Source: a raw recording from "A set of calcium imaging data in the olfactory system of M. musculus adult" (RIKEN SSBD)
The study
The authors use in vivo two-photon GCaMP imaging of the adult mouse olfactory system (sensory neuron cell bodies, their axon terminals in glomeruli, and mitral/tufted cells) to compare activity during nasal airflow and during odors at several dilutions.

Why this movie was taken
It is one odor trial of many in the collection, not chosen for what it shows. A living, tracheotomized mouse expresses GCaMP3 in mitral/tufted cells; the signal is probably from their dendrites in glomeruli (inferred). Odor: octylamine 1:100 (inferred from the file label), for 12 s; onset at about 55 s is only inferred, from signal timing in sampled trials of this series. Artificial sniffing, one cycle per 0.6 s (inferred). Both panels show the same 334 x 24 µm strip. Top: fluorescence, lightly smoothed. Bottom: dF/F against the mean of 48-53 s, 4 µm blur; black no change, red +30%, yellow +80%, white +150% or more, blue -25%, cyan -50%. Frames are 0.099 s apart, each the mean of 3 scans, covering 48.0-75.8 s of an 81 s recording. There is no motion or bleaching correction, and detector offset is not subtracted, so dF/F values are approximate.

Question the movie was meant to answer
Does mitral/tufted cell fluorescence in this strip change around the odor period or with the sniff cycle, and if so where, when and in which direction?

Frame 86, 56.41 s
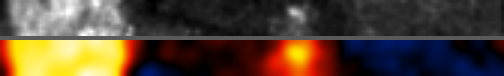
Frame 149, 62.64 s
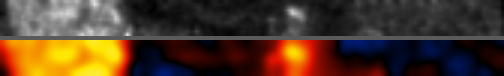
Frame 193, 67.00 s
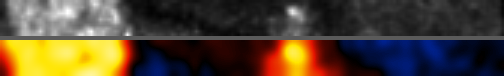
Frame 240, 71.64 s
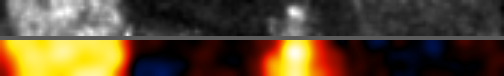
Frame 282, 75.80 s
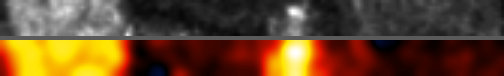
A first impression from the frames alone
Sniff-locked pulsing gives way to a nearly steady calcium plateau close to expected odor offset. Seen: the kymograph through the first tuft shows regular dark troughs about every 0.6 s until about 67.9 s, then an almost smooth bright stretch. Per the notes, troughs rise from about +66% to +95-105% while peaks barely grow. The second glomerulus keeps its small 0.6 s swing, which suggests airflow continued. Known: GCaMP3 decays over hundreds of milliseconds, so indicator decay alone cannot hold a plateau for seconds. Inference: after offset the drive became tonic, through odor lingering in mucus or tubing, prolonged receptor firing, or loss of the inhibition that had cut the response between sniffs. The last option would mean that pulsing during odor is partly shaped by inhibition. A rise in activity between sniffs without taller peaks is unusual for an ending stimulus.

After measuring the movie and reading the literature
Sniff pulsing becomes steady activity after odor ends
In all four trials of one imaged strip, a mouse smell-processing unit that pulsed with every artificial sniff lost most of that pulsing within about 2-3 seconds of the expected end of the odor and stayed about as active for seconds, while a neighbouring unit kept following the sniffs.

What cannot be tested comes first: no valve, odor or airflow trace exists, and no blank, dose series, receptor-axon or drug movie was offered. Odor offset is inferred, and the mechanism is untested.

What is seen is strong but narrow. During the presumed odor, the left glomerulus pulses once per 0.6 s sniff. From about 67-68 s the pulsing shrinks over 2-3 s. In 4 of 4 trials, all 40 later sniff cycles have a smaller swing than the smallest odor cycle of the same trial; in the gap structure, 36 of 40 do. A weak residual rhythm remains. In the main movie the glomerulus's swing falls from 0.55 to 0.21. The second glomerulus keeps its sniff rhythm in 4 of 4, so the airflow rhythm evidently continued.

Could the processing have made this? Averaging three scans gives 10 frames per second, about six per sniff, the same throughout, and no replacement rhythm appears at four other tested frequencies. At equal mean brightness the swing was three to four times larger just after onset, clipping is negligible and movement tiny. A single baseline scales all times equally. The excerpt ends at 75.8 s, so the final decay is unseen. The strip is 24 um tall and one plane.

Several measurements limit the story. The left glomerulus's mean increase exceeds its ordinary drift in only 2 of 4 trials; "stays as active" is the safe wording. A brief dip before the plateau is present in 4 of 4 but marginal in two, and absent from the gap structure in 3 of 4. Only the gap structure clearly rises (4 of 4), and its peaks rise too, unlike the reader's "peaks barely grow". The dark middle strip shares part of the slow signal.

My inference, about even odds, is that inhalation-borne odor pulses stop while slower drive persists, from odor in mucus or prolonged receptor firing, with some released suppression or recovered adaptation to explain the gap structure. The reader's inhibition idea is allowed, not demonstrated; continuous weak odor is also not excluded.

The nearest paper I opened, PMC8059884, shows glomeruli that lose inhalation coupling at higher concentration and some that outlast the odor. PMC13066794 shows post-odor OFF activity in mitral/tufted glomeruli. What is left as new is the within-trial switch from sniff-locked to near-steady activity without loss of mean, in two structures of one strip, one odor and one dose. The likely source paper was not readable and may plot it.

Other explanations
1. Release of inhibition that cut the response between sniffs (the reader's link): about 20% as main cause. For: G2 moves from about -0.05-0.06 to 0.11-0.31 in 4/4, gap rise 4/4. Against: still needs a continuing excitatory source; G1 mean rise is within drift in 2/4; PMC8059884 found suppressed M/T calcium nearly always mirrored in glutamate input. Not tested.
2. Recovery from receptor adaptation or spike block as concentration falls: about 17%. For: strong odor; gap rises above its odor level. Against: G1 onset peak (2.73) exceeds the later plateau, so the first strong input was not blocked. No dose series.
3. Delivery: continuous weak odor, or a flow change, from about 67 s: about 11%. G2's continuing rhythm argues against stopped sniffing, but G2 had its own airflow rhythm before odor and does not report odor delivery, so this is not excluded.
4. Imaging: saturation, slow indicator, motion, averaging, desynchronised patches: <=2% for the main effect. GCaMP3 decay alone cannot hold signal for 8 s (established knowledge; within-sniff falls take about 0.3 s).

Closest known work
Nearest opened: PMC8059884. Same: glutamate signals on M/T dendrites under artificial 2 Hz inhalation are sniff-locked or less so, coupling falls with concentration, some responses outlast offset, clearance suggested. Left as new: a within-trial switch from sniff-locked to near-steady at presumed offset in the same ROI with no loss of mean.
PMC13066794 (opened): M/T glomerular calcium OFF responses persist seconds and are anticorrelated with ON. Same: G2 rises after odor. Differs: no sniff-locking switch in a still-excited glomerulus in the passages read.
Opened, more distant: PMC3398873 (tonic plus phasic under imposed sniffing); PMC6597857 (long mitral responses after one inhalation); PMC3578271 (OFF juxtaglomerular cells); PMC4585128 (30 s odor, habituation); PMC6397952 (concentration decrements); PMC5890244 (sister M/T cells, first sniff).
Not readable: PMC3761593 (Patterson 2013 afterimage; id from memory); PMC3098702.

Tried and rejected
Rejected as causes: indicator ceiling and clipping, motion and desynchronised patches, rhythm moved to another frequency, sniffing stopped (G2), scattered light from the gap as the source of G2's rise (its far part rises equally).
Withdrawn or narrowed from my first version: a general G1 mean rise (only 2/4 beyond drift), strength of the G1 dip (marginal in 2/4), complete loss of rhythm (a residual remains).
Unhelpful: the dark middle strip as a control; it is dim, and its slow signal correlates with G1 during odor (0.34-0.60), so some slow brightness change or scattered light is shared.

